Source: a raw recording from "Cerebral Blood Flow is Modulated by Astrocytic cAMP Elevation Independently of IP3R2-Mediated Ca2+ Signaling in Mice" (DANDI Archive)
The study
Astrocytes wrap the brain's blood vessels. The authors ask whether raising astrocyte cAMP changes vessel diameter, and whether that needs calcium release through the IP3 receptor type 2 (IP3R2). bPAC, a bacterial enzyme that makes cAMP under blue light, was expressed in mouse cortical astrocytes by AAV.

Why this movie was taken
It is one of many recordings; wild-type mice, other knockouts, startle and whisker stimulation serve as comparisons. Here an awake female IP3R2 knockout, 14 weeks, is filmed over somatosensory cortex from above with a one-photon macroscope. Left: fluorescence of a red astrocytic calcium indicator, brighter as calcium rises; vessels are dark, single cells not resolved. Right: smoothed change from the first 14 s (mid-grey none, white brighter, black dimmer; -20% to +20%). Blue light is on from 14.2 to 15.2 s; the even flash then is light leaking into the camera. Excerpt of a longer recording, 0 to 89.4 s, three raw frames averaged per frame, about 0.6 s apart. Motion and bleaching are not corrected; blood volume, movement and bleaching also change brightness. Scale not recorded.

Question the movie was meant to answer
Without IP3R2, does the astrocytic calcium signal change after the blue-light pulse, and if so when, where and in which direction?

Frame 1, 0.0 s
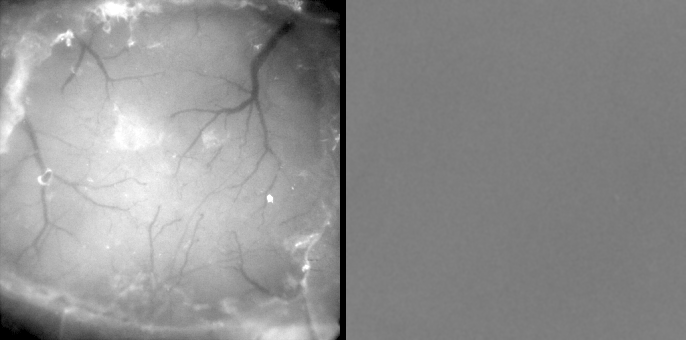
The astrocytes of this somatosensory cortex are at rest, before any blue light: the change map is almost uniformly neutral, so their pooled calcium signal sits at its baseline average. Branching surface vessels cross the tissue as dark trees because blood absorbs light and carries no indicator. The diffuse glow between them is the blurred sum of many astrocyte somata, fine processes and probably endfeet. The brighter patch in the middle of the cortex may reflect denser viral expression, while the intense rim is more likely tissue or material at the window edge, so raw brightness cannot be read as calcium level.

In astrocytes generally, Gq-coupled receptors, driven for instance by noradrenaline during arousal, generate IP3, which opens IP3R2 on the endoplasmic reticulum and releases calcium. This mouse lacks that channel, so large store-release events should be blunted, although entry across the plasma membrane and other stores remain possible. bPAC will bypass receptors and make cAMP directly inside the astrocytes. The test is whether cAMP can still move calcium up or down. Because vessel dilation would bring in more absorbing blood, a later dimming could be vascular rather than a fall in astrocytic calcium.

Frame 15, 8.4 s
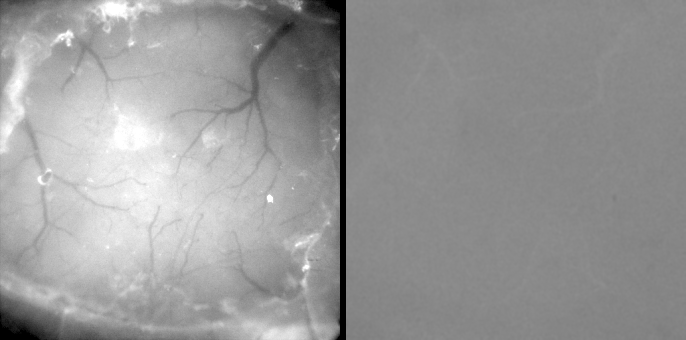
The awake cortex shows a small spontaneous shift before any blue light. The pooled astrocyte signal stays near baseline through 6.0 s, with only a slight sag of about 1% around 3 to 4 s, then lifts across nearly the whole window from about 6.6 s, by roughly 1 to 2% at 8.4 s. bPAC has not been driven, so light-evoked cAMP cannot be the cause.

The brain shifts very slightly sideways at 6.6 to 7.2 s, as the lift begins, and at 7.2 s faint paired light and dark edges line some vessels and one bright spot; the mouse probably moved. By 8.4 s the position has recovered but the large surface vessels are slightly brighter than the tissue around them, which fits less absorbing blood from mild narrowing, or a focus change. A small astrocytic calcium rise with arousal is also possible, since other calcium routes remain without IP3R2, but a faint lift with vessel-shaped contrast cannot be assigned to calcium. Any response after the pulse must exceed this spontaneous drift.

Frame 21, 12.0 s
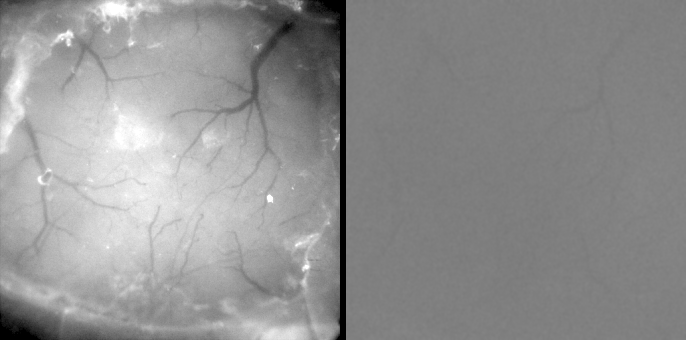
The resting cortex loses its small lift and returns to baseline, still before any blue light. The pooled astrocyte signal is near neutral by 9.0 s, rises slightly again around 10.2 to 10.8 s, then settles at or just below its baseline average by 12.0 s. These shifts of about 1 to 2% are nearly uniform and reverse within a second or so, so the earlier lift now looks like part of a resting fluctuation rather than the start of a sustained astrocytic calcium rise.

The surface vessels change more distinctly: faintly brighter than the tissue until about 10.2 s, they turn faintly darker from 11.4 s, most clearly along the large branching trunk. That fits slightly more absorbing blood, perhaps from slow spontaneous vasomotion, which is common in awake cortex, though a small focus shift could do the same. Vessel-shaped dimming can therefore occur here without bPAC-driven cAMP.

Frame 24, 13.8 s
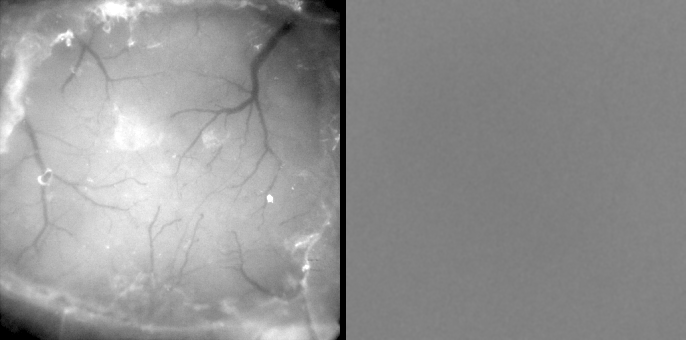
The astrocytes reach the end of their resting period with pooled calcium at baseline: the tissue signal dips very slightly around 12.6 to 13.2 s and is back near neutral by 13.8 s, no more than the fluctuation already seen. Nothing is building up just before the blue light.

The surface vessels also return to their resting state. The faint darkening along the large branching trunk is still visible at 12.6 s, weakens by 13.2 s and is essentially gone at 13.8 s, so it lasted about two seconds. A small, brief gain in blood volume that then reversed would explain this, probably vasomotion, although a slight focus shift that corrected itself remains possible.

Because baseline is the average of these same 14 s, a neutral map means only that the cortex is near its own mean, not that calcium is low. It does give the coming bPAC pulse a clean starting point, with neither tissue nor vessels visibly displaced.

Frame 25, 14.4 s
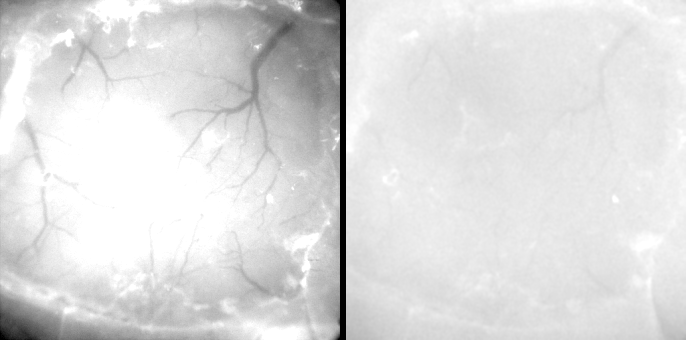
The blue pulse now reaches the cortex, and bPAC in the astrocytes is presumably starting to turn ATP into cAMP, although nothing here reports cAMP directly. The sudden brightening is not a calcium response. It appears within one frame of light onset and raises the map by well over 10% everywhere, including the rim and bright debris, which lie outside responsive tissue, as expected from blue light leaking into the camera. A real calcium change could be hidden beneath it.

The surface vessels brighten less than the tissue, so their trees stand out darker in the map. Haemoglobin absorbs blue light strongly, so blood probably sends less of the leaked light back. Dilation is unlikely so soon, because cAMP must first build up and signal from astrocyte to vessel wall.

The astrocyte and vessel responses can be judged only after the light goes off. bPAC-made cAMP should outlast the one-second pulse.

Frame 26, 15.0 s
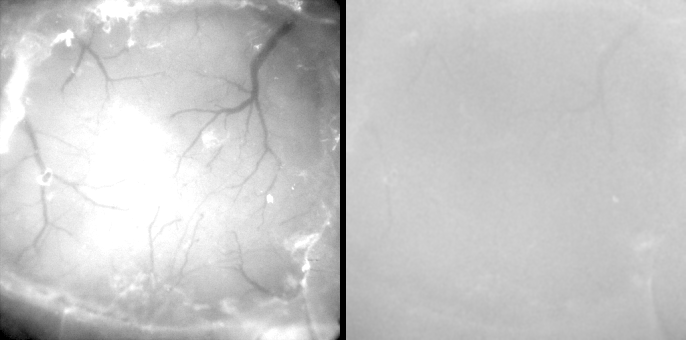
BPAC in the astrocytes is probably still making cAMP at the end of the one-second pulse, but no calcium response can be read yet. The apparent brightening falls from roughly 15% to about 10% within one frame, and it falls in the rim and bright debris as well as in cortex. Responsive astrocytes would not dim in step with inert material, so this is most likely less leaked blue light, with this averaged frame straddling the end of the pulse. It is not evidence that astrocytic calcium is dropping.

The surface vessels, especially the large branching trunk, still stand slightly darker than the tissue, though less sharply than at 14.4 s. That fading with the flash supports blood absorbing the leaked light rather than dilation. The fine branches that reappear across the bright centre are simply no longer washed out; they are not newly filled vessels. The first fully dark frames will show whether cAMP has shifted calcium without IP3R2.

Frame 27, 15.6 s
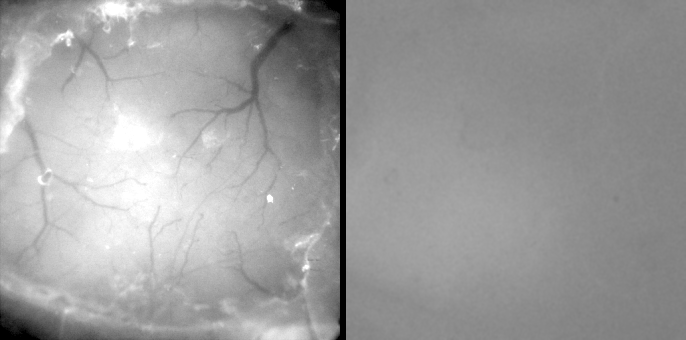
The astrocytes in the central and lower-left cortex brighten once the blue light is off, a first candidate calcium response despite the missing IP3R2. The map falls well below the flash but stays about 5% above baseline in this broad area, nearer 1% toward the right. This differs from the flash, which was nearly even and also lit the rim and debris; a bright debris spot is now slightly darker than the tissue around it, so leftover leaked light is a poor explanation. The area is bright, but the very brightest patch, just above it, gains only about 3%, so the lift does not simply follow resting fluorescence. Where bPAC is dense, or where most blue light arrives, could matter as much.

If this is calcium, cAMP is probably admitting it across the membrane or releasing it from another store. Some red indicators, however, brighten briefly after blue light without calcium (R-GECO1 does, PMC3586699), and that too would be stronger where more light lands on more indicator. The vessel trees have lost their dark contrast, supporting leaked light rather than dilation as its cause. The lift already exceeds the 1 to 2% resting fluctuation; growth or decay will be telling.

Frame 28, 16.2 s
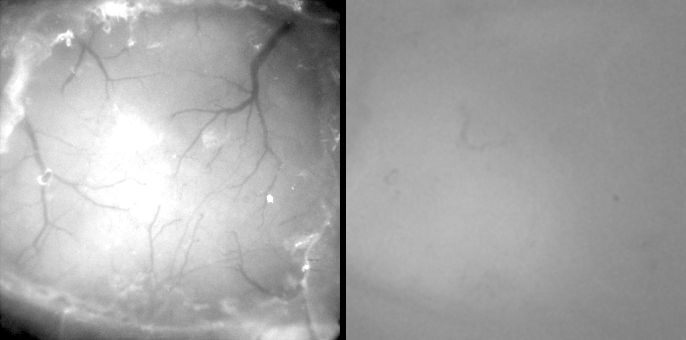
The astrocytes of the central and lower-left cortex are probably raising their calcium, even without IP3R2. The lift seen at 15.6 s grows by more than half within 0.6 s, from about 5% to about 8% above baseline, and far exceeds the 1 to 2% resting shifts. The upper cortex gains about 4% and the right about 2%. The response is centred below and to the left of the brightest patch, which itself gains only about 5 to 6%, so it does not simply track resting fluorescence; the local supply of blue light or bPAC may set the pattern.

Because the signal grows about a second after the light went off, leaked light is ruled out. Simple photoswitching of the indicator is less likely, since it should fade once illumination stops; in purified R-GECO1 it halves in 0.6 to 0.9 s (PMC3586699), although the indicator here is not named. Ring-shaped and compact bright debris stays behind as dark marks, as inert material would. The hook at the edge of the bright central patch also lit up with the leaked light, so it is probably a similar poorly responding structure.

The large trunk shows little distinct contrast, so dilation or narrowing is not yet evident. cAMP probably drives membrane calcium entry or release from other stores, but this signal cannot separate those routes, and arousal by the light could contribute.

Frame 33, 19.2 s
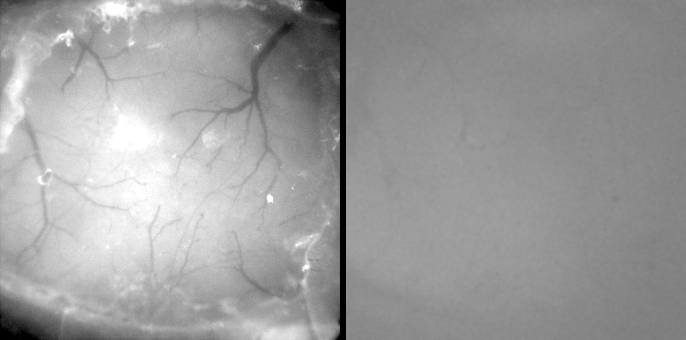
The astrocytes' calcium signal peaks and then subsides. The central and lower-left cortex holds about 8% above baseline from 16.2 to 17.4 s, eases from 18.0 s, then falls to about 4.5% by 19.2 s, while the right side is near 1%. If this is calcium, pumps and exchangers are now clearing it faster than it enters, so cAMP without IP3R2 has so far produced only a brief rise, even though bPAC-made cAMP may still be elevated. A short arousal response to the light would have a similar time course.

The surface vessels darken against the tissue as this plateau holds. The left, upper-left and large trunk vessels are all darker by 16.8 s, most so at 17.4 s, and still partly darker at 19.2 s. Part of this is only the lumen failing to brighten with the astrocytes around it, but the contrast deepens after the tissue has stopped rising, so a small gain of absorbing blood is likely. It is about as large as the resting swings and the vessel outlines do not measurably widen, so a real dilation is not shown. Such a gain need not involve cAMP: blue light alone dilates cortical arterioles in mice without opsins (PMC5290324). The hook beside the bright patch fades with the tissue signal, so it probably marks a poorly responding structure rather than a separate event.

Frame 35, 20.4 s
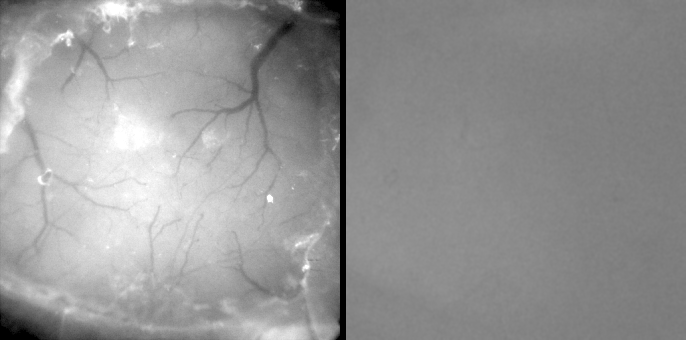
The astrocytes are still bringing their pooled calcium signal down, and about five seconds after the blue light it is close to rest. The central and lower-left cortex falls from about 4.5% above baseline to about 2%, just above the resting fluctuations, while the right side is neutral. The last of the lift remains where the response was strongest, as expected if one transient is decaying everywhere rather than a new process starting. If the signal is calcium, pumps and exchangers have nearly cleared it and, without IP3R2, nothing visibly sustains it.

The surface vessels, including the large branching trunk, are still darker than the tissue at 19.8 s and lose about half of that contrast by 20.4 s. They have now been dark for some three seconds, starting while the tissue signal was at its peak, so the likely event is a short gain in blood volume that ends with the calcium transient. It is too small and brief to call sustained dilation. The tissue keeps dimming as the vessel contrast fades, so added blood in these large vessels is unlikely to explain the decline.

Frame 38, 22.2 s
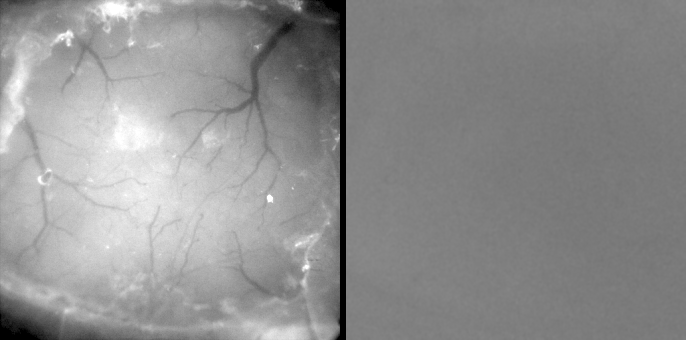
The astrocytes complete their brief transient: pooled calcium signal in the central and lower-left cortex loses its last 2% and reaches baseline by about 21.6 to 22.2 s, roughly six seconds after it first rose. The decline is slower now than between 18 and 19.2 s, as expected when clearance by pumps and exchangers weakens as calcium nears rest.

In neurons, currents gated by bPAC-made cAMP take about 10 s to halve after a brief flash (PMC8522238), so cAMP is probably still raised here. If so, calcium does not simply follow the cAMP level; entry or release may have adapted, or a short arousal response may have ended.

By 22.2 s the centre-right cortex sits about 1% below baseline. That is within resting fluctuation, so it is not yet an undershoot; bleaching or diffuse extra blood could also cause it. The large vessels leave no trace in the map, so their darkening from 16.8 to about 20.4 s has fully reversed and did not develop into sustained dilation.

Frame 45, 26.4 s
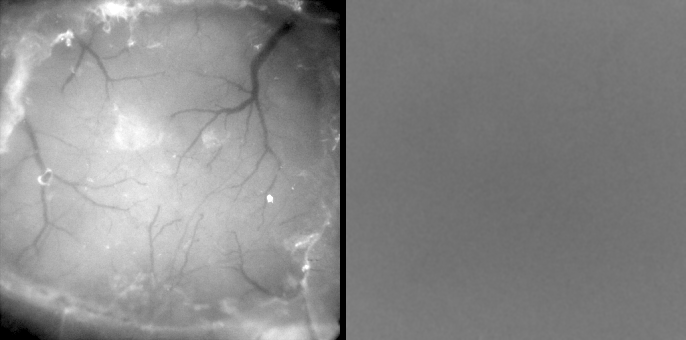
The astrocytes hold their pooled calcium signal near rest until about 25.2 s, then the signal slips below baseline. The cortex lifts by about 1% around 23.4 s, mostly on the left, and loses it again, no more than a resting fluctuation. From 25.8 s the tissue dims, and by 26.4 s the central and lower-central cortex sits perhaps 2 to 3% below baseline, with the edges less affected. That slightly exceeds the resting shifts, making this the first candidate undershoot, some eleven seconds after the light.

Bleaching should be gradual, so it does not explain most of a drop this quick. Astrocytic calcium may be falling below its resting level, for instance if cAMP still favours clearance, but extra blood would dim tissue in the same way. Here the vessels argue for some blood: the large trunk, the left vessel and the small lower vessels are all faintly brighter than the tissue from 23.4 to 25.2 s, suggesting less absorbing blood, and they lose that contrast by 26.4 s, just as the tissue dims. That refilling shows no clear dilation beyond the resting state. Whether the dip persists will decide its importance.

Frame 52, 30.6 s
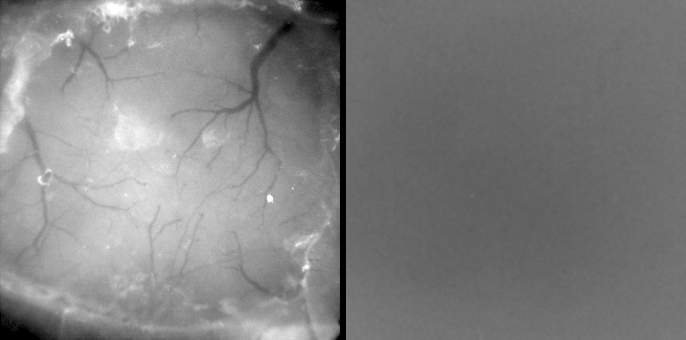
The astrocytes' pooled calcium signal sinks further below rest, but in waves rather than one smooth fall. The central cortex is about 3 to 4% low at 27.0 s, partly recovers by 28.8 s, then dims again to almost 5% below baseline at 30.6 s. This exceeds the resting shifts and strengthens the candidate undershoot. It is deepest in the central and lower-left cortex, much the same tissue that brightened after the light, and shallower at the edges.

Lower astrocytic calcium would fit if cAMP, probably now declining, had favoured extrusion or reduced entry, but this is a guess. Blood may shape the waves: at 28.2 to 28.8 s the large trunk and left vessels are faintly brighter than tissue, suggesting less blood or a slight shift just as the tissue recovers. That vessel contrast fades as the tissue dims again, without clear dilation, although small-vessel filling remains possible. A tiny bright speck in the central cortex appears at about 30.0 s. It was absent at 27.0 s, when the tissue was almost as dim, so it is brightening on its own: a locally active astrocyte or process is possible, as is a particle changing focus.

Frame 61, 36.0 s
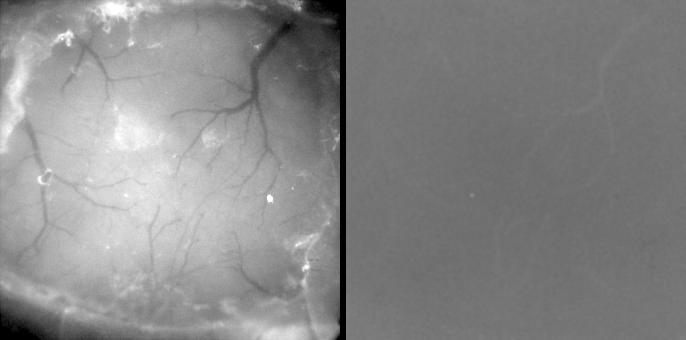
The astrocytes' pooled calcium signal rises part of the way back toward rest. The central cortex is still about 5% low at 31.2 s, remains depressed through 33.6 s, then recovers to roughly 2 to 3% below baseline by 36.0 s. If this is calcium, entry is catching up with extrusion, perhaps as cAMP declines.

Blood is a serious rival explanation. The left vessel and the trunk turn brighter than the tissue at about 32.4 s, weaken, and return from 34.2 s; the trunk stays clear to 36.0 s as the left vessel fades. This suggests less absorbing blood, probably vasomotion, though a small tilt or focus shift could do it. As at 28.8 s, vessels brighten while tissue recovers, so part of the undershoot may be vascular.

The central speck strengthens to a plateau at about 33.6 to 35.4 s, then begins to weaken. The brain does not move sideways over this time, so a slow local calcium rise in one astrocyte or process is plausible, though a bright particle shifting in focus is not excluded.

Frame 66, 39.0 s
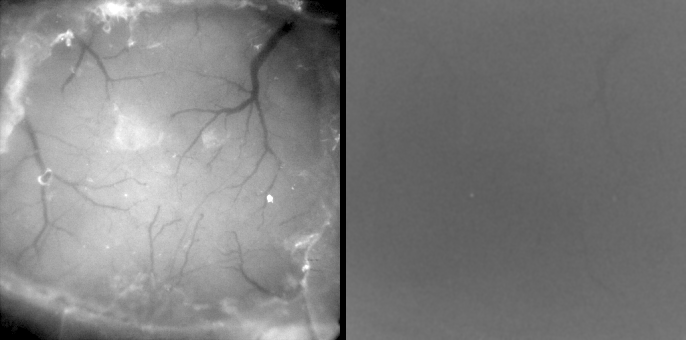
The astrocytes' pooled calcium signal stops recovering and sinks again. The tissue holds at about 2% below baseline at 36.6 s, then dims to almost 5% below by 39.0 s, with the steepest step at the end, close to the earlier trough. The dimming is again deepest in central cortex but now reaches most of the window.

The surface vessels swing the opposite way from before: the large trunk loses its faint brightness by about 38.4 s and is faintly darker than the tissue at 39.0 s, which suggests more absorbing blood. Vessels and tissue again shift together, as expected if slow vasomotion shapes these waves, although a focus change remains possible. One dark frame does not establish dilation, and a sustained calcium fall or bleaching may lie beneath the waves.

The central speck stays bright but weakens slowly through the dimming, with no sideways shift of the brain. A slow local event in one astrocyte or process fits this as well as a particle drifting out of focus.

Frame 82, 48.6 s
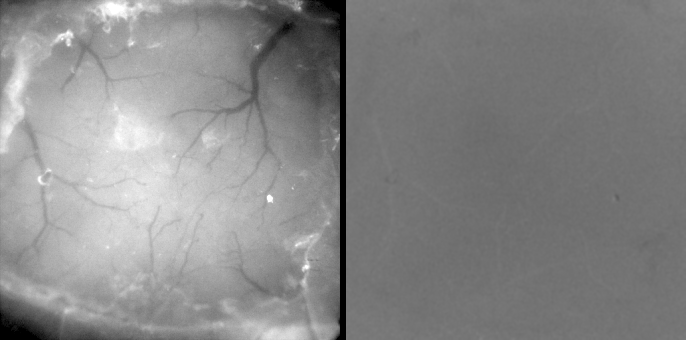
The astrocytes' pooled calcium signal stays below rest but recovers part of the way at the end. The cortex rises slightly from its 39.0 s low, wavers at about 3 to 5% below baseline through 46.8 s, then lifts to roughly 2 to 3% below by 48.6 s, with the centre still lowest. More than thirty seconds after the pulse, this could be calcium returning as cAMP declines, above a small loss to bleaching.

The large trunk loses its faint darkness by 39.6 s, so 39.0 s did not begin a dilation. The left vessel turns faintly bright at 43.8 to 44.4 s, fades, and returns at 48.6 s as the tissue lifts, again fitting less absorbing blood through slow vasomotion. The brain also moves very slightly sideways at 47.4 to 48.6 s, and inert debris shows dark edges then, so movement adds to this last change.

The central speck dims by 42.0 s and is nearly gone by 43.8 s, completing a rise and fall of about fourteen seconds. A particle passing through focus could do this, but so could slow calcium activity in one astrocyte or process that does not need IP3R2.

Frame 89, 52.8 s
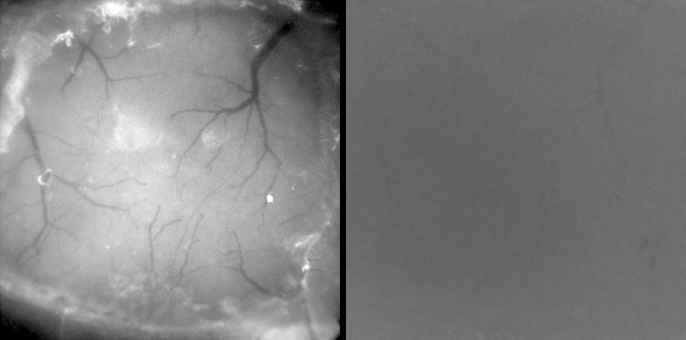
The astrocytes' pooled signal swings through another wave: it climbs to perhaps 1 to 2% below baseline by 49.8 s, then sinks again to about 4 to 5% below by 52.8 s, deepest in central and lower-left cortex. The recovery I linked to calcium returning at 48.6 s was therefore temporary. Bleaching cannot explain a loss this quick that follows a rise, although it may lower the level beneath the waves.

The vessels move with the tissue once more. The left vessel is faintly bright at 48.6 to 49.2 s and the large trunk at 49.2 to 49.8 s, close to the tissue's peak; both lose that contrast by about 50.4 s, and the trunk is faintly darker at 52.8 s. Blood volume probably falls and then rises through vasomotion, which in mouse cortex often cycles at around 0.1 Hz. That strengthens a vascular contribution to these waves, though a focus change or coupled astrocyte calcium shifts remain possible. Sustained dilation is still not evident.

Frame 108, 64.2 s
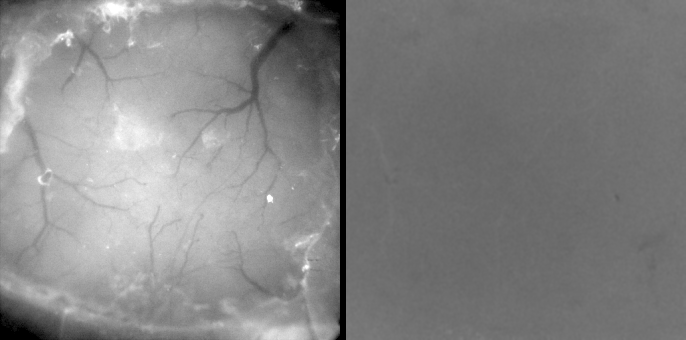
The astrocytes' pooled signal settles below rest rather than recovering. It touches about 5% low at 54.0 s, eases to about 3.5 to 4% by 54.6 to 55.2 s, dips slightly around 56.4 and again near 61.2 s, then lifts to about 3.5% low at 64.2 s, with the central cortex still lowest. The waves are now shallower, and nearly fifty seconds after the pulse no second calcium rise appears. A lowered calcium level could persist if entry stayed reduced, but accumulated bleaching or extra small-vessel blood would look the same.

The left vessel and the large trunk are both faintly brighter than the tissue at 54.6 s, lose part of that contrast, and brighten again at 64.2 s, both times as the tissue lifts. This again fits vasomotion briefly reducing blood volume, and sustained dilation remains unsupported. Inert debris at the window edge has stayed slightly darker than its surroundings since about 50 s, which suggests slow drift in position or focus, or its own bleaching, and makes this small offset weak evidence for a calcium fall.

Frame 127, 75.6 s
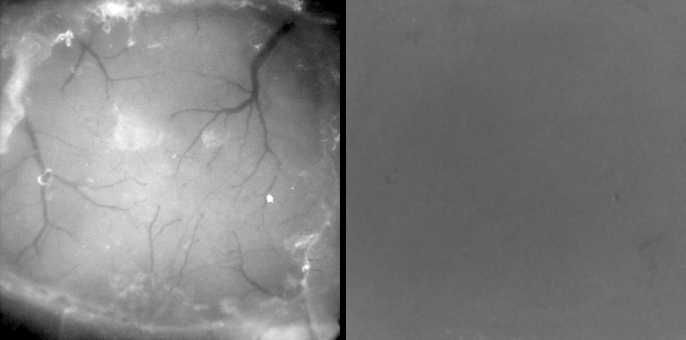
The astrocytes' pooled signal shows no lasting recovery. It holds at about 3 to 3.5% below baseline through 67.8 s, dips to almost 5% at 69.0 s, rebounds by about 1% at 69.6 to 70.2 s, then reaches about 5% below by 71.4 to 72.0 s and stays near there to 75.6 s. The central and lower-left cortex remains lowest and the edges are less affected.

The left surface vessel is faintly brighter than the tissue at 64.2, 69.6 and 73.8 s, each time as the tissue lifts slightly or starts to, and the large trunk joins at 73.2 to 73.8 s. Vessel blood volume therefore still appears to shape the quick waves, probably through vasomotion. It does not set the low level itself, since these vessels are no darker than before and show no sustained dilation, though unresolved small vessels could still hold extra blood.

A minute after the pulse, bPAC-made cAMP has probably fallen, so a persistent calcium decrease would need a lasting change in entry or extrusion. Gradual bleaching beneath slow fluctuations could account for the slow part of the decline.

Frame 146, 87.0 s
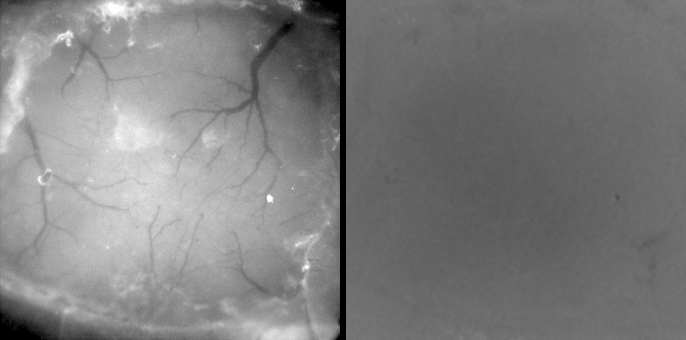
The astrocytes' pooled signal stays low, about 5% below baseline in central and lower-left cortex at 87.0 s, while the upper-right cortex is only about 2% low. More than seventy seconds after the pulse, no second calcium rise has appeared. A lasting calcium decrease is possible, but bleaching would also persist and could be deepest where excitation light is strongest, probably near the centre.

The vessels show a clearer, separate event. The left vessel is faintly bright at 77.4 s, the large trunk joins by 78.6 s, and several trees across the window stand brighter than the tissue, most strongly at 81.6 to 82.8 s; this collapses by 84.0 s, and the trunk alone brightens briefly again around 85.8 s. Such a coordinated, reversible change suggests less absorbing blood, from vasomotion or brief arousal-linked narrowing, though a focus change could mimic it. The central tissue lifts by only about 1% as the event starts, at 78.6 to 81.0 s, and is back near 5% low while the vessels are brightest, so blood in these surface vessels does not by itself set the low tissue signal; unresolved small vessels still could.

